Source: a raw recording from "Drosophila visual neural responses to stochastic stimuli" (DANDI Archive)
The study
The authors image neurons of the motion-detection circuit in the optic lobe of living fruit flies by two-photon microscopy during visual stimulation. They alter ion channel expression in single cell types to ask how the timing of excitatory and inhibitory inputs to the direction-selective T4 and T5 cells relates to the speed tuning of motion detection.

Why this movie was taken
It is one of many recordings comparing Tm3 neurons, excitatory medulla inputs to T4, in control flies and flies with channel knockdowns. This female carries RNAi against the potassium channel slowpoke in Tm3. The single panel shows Tm3 axons with GCaMP6f (grey, brighter when calcium rises; 930 nm excitation). The session used visual stimuli, but what was shown during this clip, and when, is not stored. The clip is an excerpt (raw frames 1087-1866 of 11577), 4 raw frames averaged per movie frame, about 0.31 s apart, 0 to 59.69 s; times assume the stated 13 Hz rate (the series header says 3 Hz). Averaging hides faster changes. Light smoothing, fixed contrast; frames appear already motion-corrected, so jumps or black margins may occur; bleaching is uncorrected. Uniform flicker or horizontal stripes are probably stray stimulus light. Scale and orientation are unknown. The clip was not chosen for its content and may be uneventful.

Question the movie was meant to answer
How does calcium in Tm3 axons vary over time and between places during visual stimulation when slowpoke is targeted by RNAi in these cells?

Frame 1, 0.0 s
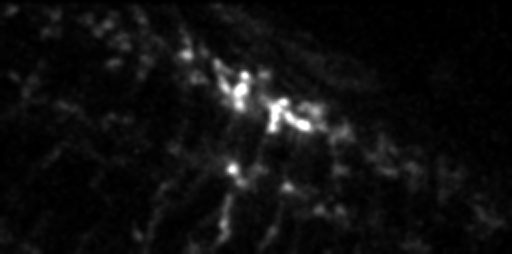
Tm3 neurons are columnar cells of the fly's ON pathway, and this plane cuts through many of their axons. From other work, light increments relieve Tm3 of inhibition from L1. Its graded depolarization then opens calcium channels in terminals in the deep medulla, where it releases acetylcholine onto T4 dendrites, and its axon continues to the lobula. Slowpoke is the BK channel, opened jointly by depolarization and calcium, so it normally helps repolarize the membrane and curb further calcium entry. Knocking it down in Tm3 could prolong or enlarge calcium signals and so shift the timing of excitation reaching T4, though other potassium currents may compensate.

At this moment the terminals are unequal. Two neighbouring clusters of branched, swollen arbor outshine the dimmer boutons continuing along the same oblique band, which is probably a synaptic layer, perhaps the terminal layer of the medulla. Thin processes with scattered varicosities run roughly across that band, and are likely axon shafts linking layers. The bright clusters may hold more calcium, perhaps because their columns view a brighter part of the stimulus, but more GCaMP6f or better focus would look the same in one frame. Only changes over time can separate activity from these fixed differences.

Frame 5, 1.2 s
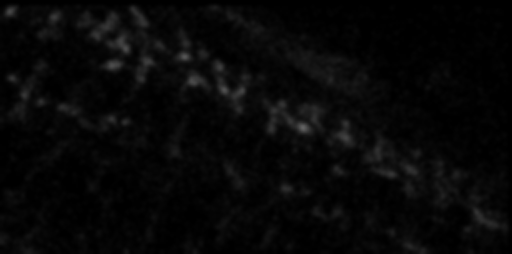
The two bright terminal clusters were in a calcium transient that is now ending. Their signal falls steeply over the first 0.6 s, then eases to about the level of their neighbours by 0.9-1.2 s. The same branches remain recognisable, so calcium explains most of their earlier excess better than GCaMP6f content or focus. The varicosities and shafts below fade alongside them, as expected if they belong to the same depolarized columns.

Terminals at the band's upper end, and a thin process beside them, instead brighten two- to threefold by 0.3 s and then fade. Tm3 columns are therefore active at different times, probably because the stimulus lights different points of the retinotopic map.

Calcium channels have probably closed as the membrane repolarized, perhaps under renewed L1 inhibition, leaving pumps and exchangers to clear calcium. GCaMP6f's own decay also shapes this fall. Recovery within about a second shows that the knockdown does not lock calcium high, but without controls, slowing cannot be judged.

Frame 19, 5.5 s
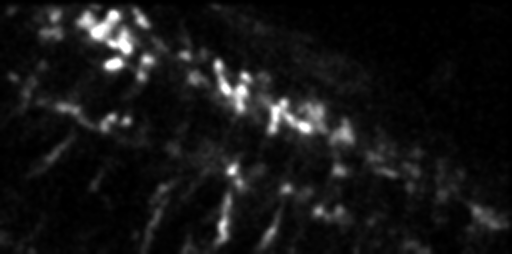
Tm3 columns fire a strong calcium transient after a quiet spell, with neighbouring groups about 0.3 s out of step. From 1.2 to 4.0 s the terminals stay near a low baseline with only small fluctuations, so the knockdown causes no obvious sustained calcium load here. By 4.9 s one cluster near the band's upper end has brightened slightly. It is intensely bright by 5.2 s, while the branched clusters midway along have barely begun; these rise about fivefold by 5.5 s, with the varicosities and shafts beneath them.

Calcium entry in each group therefore rises mostly within about 0.3 s, probably because a light increment relieved these cells of L1 inhibition and depolarization opened calcium channels. The upper-end columns lead, as expected if light changed there first. The shafts may have their own channels or receive some spreading calcium.

Terminals between the bright clusters and many further down the band also rise, but only about 1.5- to 4-fold. The dark area outside the neuropil barely changes, so stray light or a uniform gain change cannot explain the pattern. A patterned stimulus driving some columns more than others is likelier. BK channels would normally oppose such a rise, but their loss cannot be judged without controls.

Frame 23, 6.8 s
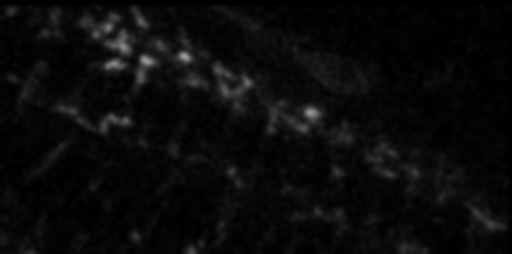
The Tm3 transient passes its peak and collapses, but not in all columns at once. The upper-end cluster is already losing calcium at 5.8 s, while the midway clusters and the terminals just beyond them are still filling. These then fall steeply to near baseline by 6.8 s. The decline thus repeats the 0.3 s stagger of the onset. Light changing at different times across the retinotopic map would explain this, although the clip cannot show whether it moved or flickered.

A smaller response follows: near 6.5 s a bouton beside the upper cluster and a pair of varicosities beneath it brighten while the midway terminals fade, then dim by 6.8 s. One midway bouton also outlasts its neighbours, perhaps because it belongs to another cell.

Channel closure and calcium clearance probably drive the decline, blurred by GCaMP6f's own kinetics. Even this large transient ends within about a second, so repolarization does not fail here despite the slowpoke RNAi. Remaining BK channels or other potassium currents may contribute.

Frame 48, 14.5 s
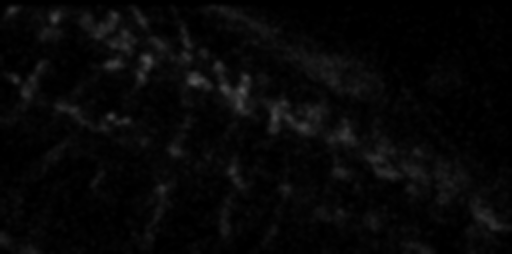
Separate groups of Tm3 columns fire strong calcium transients in turn. At 8.0 s the terminals just above the midway clusters are intensely bright, together with their shafts and deeper varicosities. They are quiet by 9.2 s. At 10.5 s the midway terminals respond while the first group stays mostly low, and all are near baseline by 12.0 s.

Thin processes visibly join bright terminals to co-active varicosities at 10.5 s, supporting the earlier idea that these are compartments of the same axons. One branch between the two groups brightens both times, more at 8.0 s, so it may belong to a column whose receptive field overlaps both stimulated areas. Patterned light reaching neighbouring retinotopic points in turn is likely, but two responses do not establish motion.

Each group recovers within 1.2-1.5 s, again arguing against a lasting repolarization failure after slowpoke RNAi. The faint, widespread brightening at 14.5 s is too small to call a response.

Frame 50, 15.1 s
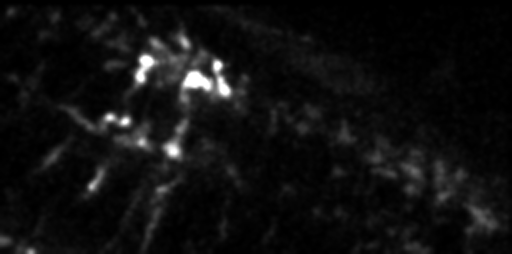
A compact group of neighbouring Tm3 columns enters a strong calcium transient. A few terminals and deeper varicosities are already brighter by 14.8 s, but most of the rise comes in the next 0.3 s. Calcium channels probably opened quickly as a light increment relieved these cells of L1 inhibition, although GCaMP6f's cooperative calcium binding can exaggerate such a jump.

A shaft now joins the brightest terminal to a varicosity deeper in the neuropil, again suggesting that one axon's compartments are active together. In the branched midway cluster, by contrast, one arm brightens more than fourfold while its neighbour barely changes, so these arms probably belong to different cells with different receptive fields.

Most of the terminals flanking the active group stay close to their resting level, whereas those near the band's far end rise two- to threefold at the same time. Two separate parts of the retinotopic map are therefore driven together, strongly in one and weakly in the other, as a patterned stimulus would do. No clear suppression of the neighbours is visible, partly because their calcium is already low. This onset says little about slowpoke loss; the coming decay will be more informative.

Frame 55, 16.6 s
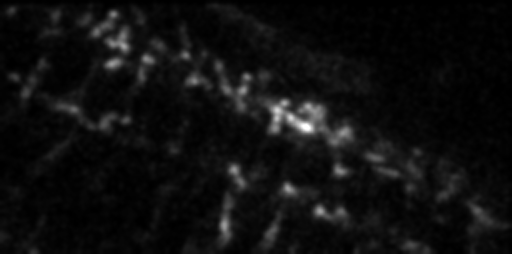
Tm3 activity passes from one group of columns to others. The compact group peaks around 15.4 s, loses calcium from 15.7 s and is near baseline by 16.6 s, as channels probably close and pumps clear the load. Terminals beside it toward the band's upper end rise later and less, peaking near 16.0 s, and partly persist. Terminals further down the band then brighten sharply between 16.3 and 16.6 s, together with the shafts and varicosities beneath them. Patterned light reaching successive retinotopic points would explain this, but the activity spreads to both sides, so it does not indicate a single direction.

The deep varicosity joined to the brightest terminal fades about 0.4 s sooner than that terminal. It may clear calcium faster or have taken in less, though display saturation hides the terminal's early decay.

The far-end terminals, which rose modestly with the compact group, fall back as the midway ones take over. Their fall is the end of their own small response, so it does not by itself show surround inhibition. Recovery of the compact group again takes about 1.2 s, so any slowing from slowpoke loss is not evident without controls.

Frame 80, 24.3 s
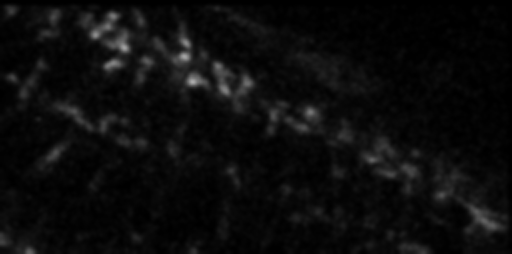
Tm3 columns pass activity along the band, return to a low calcium baseline, and then a wider set fires in a new order. The midway clusters, their shafts and the paired deep varicosities peak at 16.9 s. The upper-end terminals follow at 17.2-17.5 s, and by 17.8 s those above the midway clusters are bright as the terminals just beyond have faded. Nearly all are dim from 19.1 to 21.8 s, apart from a small response in one upper terminal. Repeated transients therefore leave no visible calcium build-up despite the slowpoke RNAi.

The next response starts at 22.5 s in part of the midway clusters and the terminals just beyond them. The upper end joins by 23.1 s and the response extends further down the band, while the terminals between the two peak only at 23.7-24.0 s. At 5.2-5.5 s the upper end led instead. Light probably reached overlapping retinotopic points in a different order, although this does not establish motion. By 24.3 s most of these groups have fallen.

The paired deep varicosities rise and fade with the terminals just beyond the midway clusters, suggesting that they belong to those columns' axons. The brief plateaus and mixed timing do not allow slowed decay to be judged.

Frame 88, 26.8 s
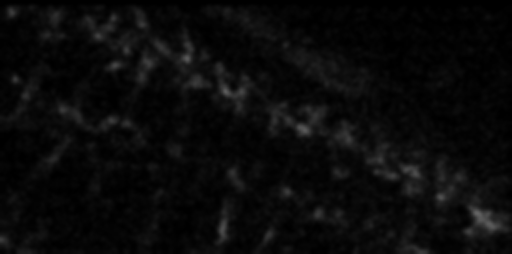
The calcium response across the Tm3 columns finishes out of step, and a different part of the array then starts a smaller one. At 24.6 s the upper-end terminals are already losing calcium, while the branched midway terminals and those at the band's far end rise with several deeper shafts. The far-end terminals fade by 25.2 s. The midway ones peak at 24.9 s, have lost about half their signal by 25.2 s and are near baseline by 25.8 s. Inputs to these columns therefore probably ended at different times, as expected if patterned light left different retinotopic points in turn.

One upper terminal briefly brightens at 26.2-26.5 s. By 26.8 s it has dimmed, as the far-end terminals, an elongated midway bouton and a deep shaft brighten again. The shaft also rose with the far end at 24.6 s, so it may share that input. Stray light outside the neuropil also begins to rise slightly at 26.8 s, so a new stimulus may be starting.

This partial response soon after recovery shows that the columns stay excitable despite the slowpoke RNAi. It does not show whether their decay is slowed.

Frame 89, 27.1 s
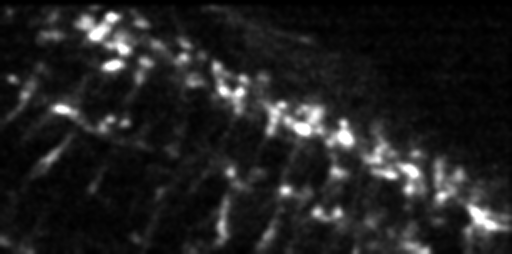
Tm3 columns along almost the whole band take in calcium together, in the broadest and largest response so far, probably because the visual display has just brightened. Stray light outside the neuropil jumps in the same 0.3 s to about three times its earlier level, with faint horizontal stripes. Terminals from the upper end through the midway clusters to the far end go from near baseline to intensely bright, with many deep varicosities and shafts, including the paired ones below the midway region. Only the far-end terminals and a few others had a head start at 26.8 s.

The stray light itself adds only a few percent of the terminals' rise, so most of the signal is calcium. In other work Tm3 calcium rises at light onset (PMC6845231), and a wide-field increment would relieve many columns of L1 inhibition at once. Terminals between the upper and midway clusters rise less, so the drive or the cells' sensitivity is still uneven. Boutons look sharper and a thin process appears in the haze beside the band, so a small focus shift may add to the rise but hardly explains its size.

This synchrony shows that widely spaced columns remain responsive despite the slowpoke RNAi. Whether the knockdown enlarges the rise cannot be told without controls.

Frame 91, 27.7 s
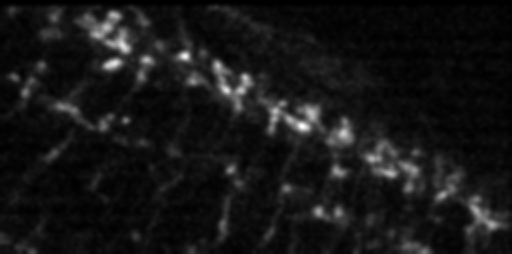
Tm3 columns along the whole band are now losing calcium after their shared response, although the stray light stays at its new high level. The calcium falls while the brighter light persists, so these cells are probably giving the transient ON response known for Tm3 (PMC12672718) rather than following the light's end.

The decline is slightly out of step. By 27.4 s the terminals beyond the midway clusters have dimmed by 10-25%, while the upper-end terminals remain intensely bright; these drop mostly in the next 0.3 s. One terminal between the upper and midway clusters brightens further instead and stays bright, so it may have a later or more lasting input.

Deep compartments also differ. A single varicosity below the midway clusters loses almost half its signal by 27.4 s, whereas the paired varicosities barely change and then fall with the terminals. Rapid clearance is therefore not common to all deep varicosities, and input timing or local calcium handling could explain the difference.

Channels are probably closing as the cells repolarize or adapt, with pumps and exchangers removing calcium. Many terminals are still well above baseline at 27.7 s, but GCaMP6f kinetics and the continuing light contribute to this tail, so it is not evidence of slowing by slowpoke RNAi.

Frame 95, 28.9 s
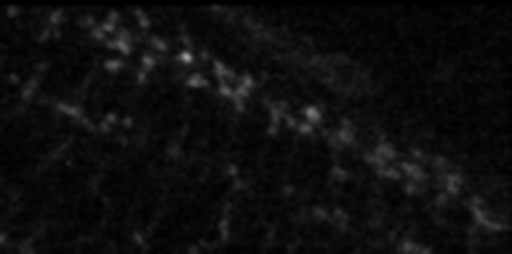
The Tm3 columns finish their shared response but do not all return to their earlier resting level. The signal falls quickly to 28.0 s, then more slowly, and by 28.9 s most terminals hold about 1.2 to 2 times the level of the quiet spell at 20-22 s. Stray light is still raised, so part of this may be a sustained response to the brighter display. Tm3 is mainly transient in other work, and GCaMP6f's tail or a focus change could contribute, so slowpoke loss need not be invoked.

Thin shafts and single deep varicosities fade strongly. Their high surface-to-volume ratio would speed pump-driven clearance, though small processes also simply drop below visibility sooner. The paired varicosities fall in step with the terminals just beyond the midway clusters.

Two terminals keep the most signal. One round midway bouton, which also outlasted its neighbour at 6.8 s, stays above the elongated bouton beside it and at about twice its quiet level. The terminal between the upper and midway clusters remains about three times its quiet level. Both were dim before, so high fixed fluorescence cannot explain them; they may belong to cells with more sustained input.

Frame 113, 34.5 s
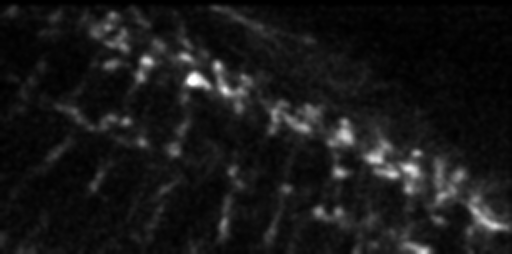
The Tm3 columns hold a low but slightly raised calcium signal under steady light until 31.7 s, then respond twice as the light begins to fluctuate. Stray light is even from 28 to 32 s and swings strongly from 32.6 s, falling to about half at 33.2 s and recovering by 34.2 s. In other work Tm3 responds transiently to light increments, so such wide-field fluctuation would drive many columns repeatedly.

By 32.6-32.9 s terminals from beyond the midway clusters to the far end rise two- to threefold, and they partly fall by 33.5 s. By 34.5 s they rise much further, joined by terminals nearer the upper end and by shafts, single deep varicosities and the paired ones. The upper-end terminals rise less, so this drive is broad but not uniform. A thin process also sharpens in the haze beside the band, so focus may contribute.

The round midway bouton and the terminal between the upper and midway clusters stay well above their level before the light rose, while the haze is unchanged; both then brighten further at 34.5 s. This fits a sustained signal with added transients, although the round bouton also changes shape with focus.

The calcium before these responses is steady, which argues against progressive accumulation after slowpoke RNAi.

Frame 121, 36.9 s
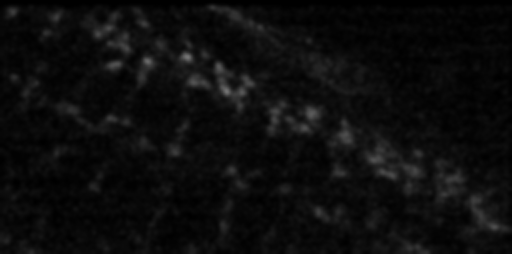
The Tm3 columns recover from their broad response, losing calcium quickly at first and then more slowly. Terminals from beyond the upper end to the far end fade slightly by 34.8 s and much more by 35.4 s, then decline to a low level by 36.9 s, as channels probably close and pumps remove the load. A slight return near 35.7 s, in an upper terminal, the midway clusters and a varicosity below them, could be a weak second input, since stray light keeps fluctuating until about 36.6 s. Repeated drive could therefore prolong the tail, which cannot be attributed to slowpoke RNAi.

The paired deep varicosities lose most of their rise by 35.4 s, somewhat faster than the terminals just beyond the midway clusters. One shaft and its varicosity below the midway clusters stay bright until about 36.0 s. The deep compartments thus follow different inputs as much as any fixed clearance rate.

The round midway bouton again outshines its elongated neighbour as that neighbour fades, consistent with separate cells or with a more sustained signal in the round one. The haze beside the band also regains its outline, so focus may contribute to this switch.

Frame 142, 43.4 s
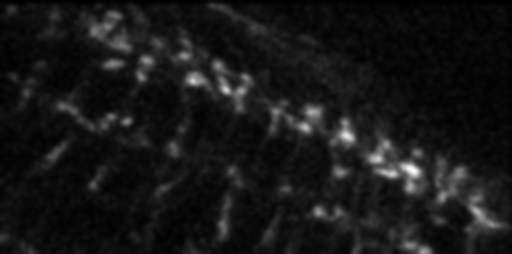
The Tm3 columns rest at low calcium while the light is steady, then respond twice as it begins to fluctuate again. Terminals vary weakly from 37.5 to 41.8 s, so the earlier broad responses leave no growing calcium load despite the slowpoke RNAi. One deep shaft brightens near 38.2 s with little change in nearby terminals; its own terminal may lie outside the plane, or focus may have shifted.

At 42.2 s calcium rises in columns across the band, mostly 1.5- to 3-fold and most at the far end, then falls back by 42.8 s. Stray light drops at 42.5 s almost to its level before 27 s, so the display probably went dark briefly, and returns by 43.4 s. From 43.1 s terminals from the upper end to the far end brighten more strongly, above all beyond the midway clusters, with the paired deep varicosities and many shafts. A light increment after that dark moment probably relieved many columns of L1 inhibition, though unevenly. The trigger of the 42.2 s response is less clear, as each frame averages about 0.3 s.

The elongated midway bouton rises more than its round neighbour and overtakes it. Both gain signal, so opposing inputs are not needed; separate cells with different drive or focus would suffice.

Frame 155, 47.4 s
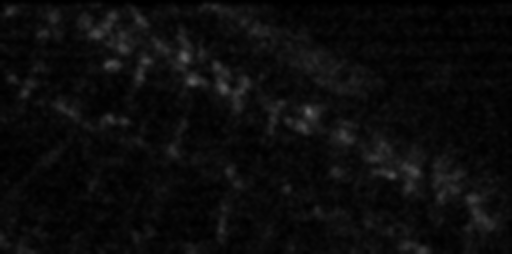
The Tm3 columns keep their calcium raised for more than 3 s, the longest response so far, and then lose it across the array. Stray light fluctuates strongly until 46.8 s and is steady from 47.1 s, so repeated light increments, probably over much of the visual field, are the likeliest reason for the long response.

Terminals decline unevenly until 45.5 s, when the branched midway clusters stand out as those further down the band fade. Many terminals and shafts then regain signal in two steps, near 46.2 s and 46.8 s, with a dip at 46.5 s between them. Renewed light probably sustained the drive, although focus may contribute to the dips.

The steepest loss comes between 46.8 and 47.4 s, just as the fluctuation stops, when terminals, shafts and deep varicosities fall together. Clearance that fast suggests that continuing input, rather than failed repolarization after slowpoke RNAi, prolonged the response.

The paired deep varicosities hold much of their signal until 44.9 s, fade by 45.2 s with the terminals further down the band, and regain only a little at 46.8 s. Calcium therefore follows a similar course in these compartments, with smaller late responses in the pair.

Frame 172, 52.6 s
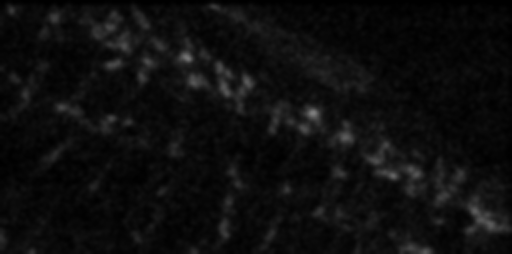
The Tm3 columns stay near a low calcium level for about 5 s, with only weak, local fluctuations, while stray light is nearly steady. The long response thus ended with the light fluctuation, and no visible calcium load is added by it despite the slowpoke RNAi, although GCaMP6f would not resolve a small one.

The elongated midway bouton and a process below the midway clusters rise slightly at 48.3 s and subside by 49.8 s. The branched terminals nearer the upper end gain a little at 51.4-51.7 s. From 52.0 s, as stray light starts to vary again, the round midway bouton and the terminals just beyond it brighten by 52.3 s, followed by those toward the far end at 52.6 s. These later gains are probably the start of a visual response, but shafts and boutons also sharpen, so focus could explain part of them.

The round midway bouton spreads into an arc at 48.3 s with little change in total signal and without any broad response, then looks compact again by 51.7 s. Focus therefore changes its shape, and accounts for at least part of its switches with the elongated neighbour.

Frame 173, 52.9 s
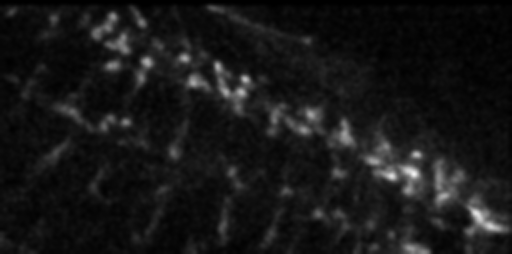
Tm3 columns along most of the band begin another shared calcium response, strongest toward the far end. Terminals there rise about 2.5- to 3.5-fold within 0.3 s, including a small bouton that was barely visible before, while the midway and upper-end terminals gain about twofold. The far-end rise at 52.6 s was therefore probably the start of this response, much as at 26.8 s. Stray light has been varying since 52.0 s and falls slightly in this frame, so it does not add to the rise. Fluctuating light probably relieved many columns of L1 inhibition, with stronger or earlier drive at one end of the retinotopic map.

Focus may also have shifted: a thin, sharp process stands out from the haze beside the band, and shafts and boutons become crisper even where they gain little. That process has brightened with most broad responses, though, so it may itself be a neurite carrying calcium. The round midway bouton gains less than its elongated neighbour. Sharpening alone hardly explains the large far-end gain, but could add to the weaker rise elsewhere. The columns clearly remain responsive despite the slowpoke RNAi; only the decay could hint at altered repolarization.

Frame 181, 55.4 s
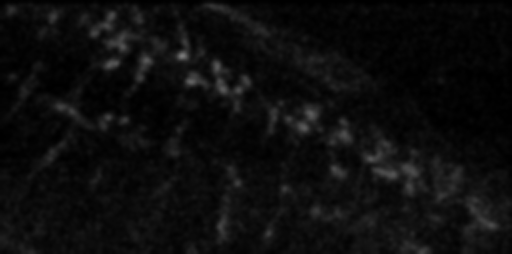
The Tm3 columns end this response quickly, and a weaker one follows before calcium nears its low level. The far-end terminals, which had risen most, lose much of their signal by 53.2 s and most of it by 53.8 s, and the small bouton that had appeared there almost vanishes. Deep shafts and varicosities fade alongside them. Calcium channels have probably closed, with pumps and exchangers clearing the load. The thin process in the haze fades over the same interval, so focus may exaggerate the drop.

The slender process at the very end of the band fades more gradually, remaining distinct until 54.2 s. It may have longer input or slower clearance. At 54.8 s calcium rises again by about 1.3- to 1.8-fold in terminals along most of the band, with single and paired deep varicosities and shafts, and subsides by 55.1 s. Stray light rises until 54.5 s and drops sharply at 54.8 s, so the display is still fluctuating; frames this long cannot show which change evoked the response.

The first response is brief beside the more than 3 s one after 43.4 s. The same array can thus end quickly despite the slowpoke RNAi, supporting continued input as the cause of that longer response.

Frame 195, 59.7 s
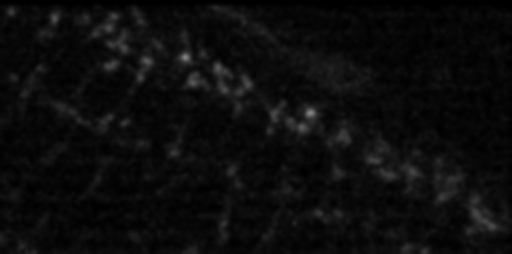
Tm3 columns along the whole band give one more shared calcium response, weaker than the one at 27.1 s, and then recover. Terminals rise slightly at 55.7-56.0 s, dip at 56.3 s and rise much further by 56.6-56.9 s, together with shafts and deep varicosities, so calcium again increases along the axons. Stray light dips at 56.3 s and returns just before and during the larger rise, as expected if a light increment relieved many columns of L1 inhibition. Most of this signal is gone by 57.5 s and the array is dimmest near 58.2 s, as channels probably close, pumps clear the load and the light steadies.

By 59.1-59.7 s the slender far-end process and the round midway bouton regain some signal while most terminals stay low. The bouton is again prominent when the broad response is over, which fits either focus or a more sustained input.

The clip ends with low calcium, mostly 1 to 1.6 times the quiet level before the light rose at 27 s and declining since, so slowpoke RNAi causes no progressive build-up over this minute. Transients in this clip fall to half in about 0.5 s, compared with about 0.4 and 0.9 s in two control flies. Those stimuli were not matched, so whether the knockdown slows or enlarges transients remains open.

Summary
Tm3 neurons carry ON signals column by column to T4. From other work, light increments relieve Tm3 of L1 inhibition, and its depolarization opens calcium channels in terminals that release acetylcholine. BK channels encoded by slowpoke normally help repolarize such cells.

Until about 26 s, groups of columns took in calcium at different times: two midway clusters at 0 s, upper-end then midway clusters at 5.2-5.5 s, neighbouring groups in turn at 8.0 and 10.5 s, a compact group at 15.1 s, the midway clusters again at 16.9 s, and a wider set in a new order from 22.5 s. At 27.1 s stray stimulus light about tripled and nearly the whole array responded together. Later broad responses, including those around 32.9, 34.5, 42.2, 43.4, 52.9, 54.8 and 56.9 s, fell within three roughly 5 s spells of fluctuating stray light; calcium stayed low in the steady spells between. Shafts and deep varicosities often rose with the terminals. Most transients ended within 1-2 s, but the array stayed active for over 3 s from 43.1 s while the light fluctuated.

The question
The movie answers this partly. With slowpoke targeted, Tm3 axon calcium varies as brief transients, staggered between places at first, then broad and nearly synchronous but uneven. Staggered activity shows best at 5.2-5.8 and 15.1-16.9 s, broad activity at 27.1-27.7 and 43.4 s, and low states at 12-14 s and 38.5-41.8 s. After 27 s most terminals rest slightly higher, and one upper terminal two- to threefold higher, without progressive build-up. Stray light gives the rough timing of wide-field changes, not the pattern shown. Transients fall to half in about 0.5 s, between two control flies (about 0.4 and 0.9 s), and other slowpoke RNAi flies vary as widely. Stimuli were unmatched, and averaging, GCaMP6f kinetics and focus blur fast differences, so an effect of the knockdown cannot be judged.

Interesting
First, activity changes from staggered groups to most of the array at 27.1 s, together with the step in stray light. A switch from a darker patterned stimulus to brighter wide-field light explains this better than a network state change. I am confident of the coincidence and fairly confident of the cause. The stored stimulus records would test it.

Second, calcium falls within about 2 s of 27.1 s although the light stays on, and later responses to fluctuating light are mostly smaller. This fits Tm3's transient ON response, and in other work a changing surround also reduces Tm3 responses (PMC10256145). Adaptation, weaker contrast or focus could contribute. My confidence is moderate. Matched light steps with and without a flickering surround would separate these.

Third, the deep varicosity joined to the brightest terminal at 15.1 s falls to half about 0.4 s before that terminal. Calcium entry or clearance may differ between compartments, but saturation of the terminal in the display could explain part of it. My confidence is low. Sparse labelling of single Tm3 cells, lower gain and identical flashes in control and knockdown flies would test it.

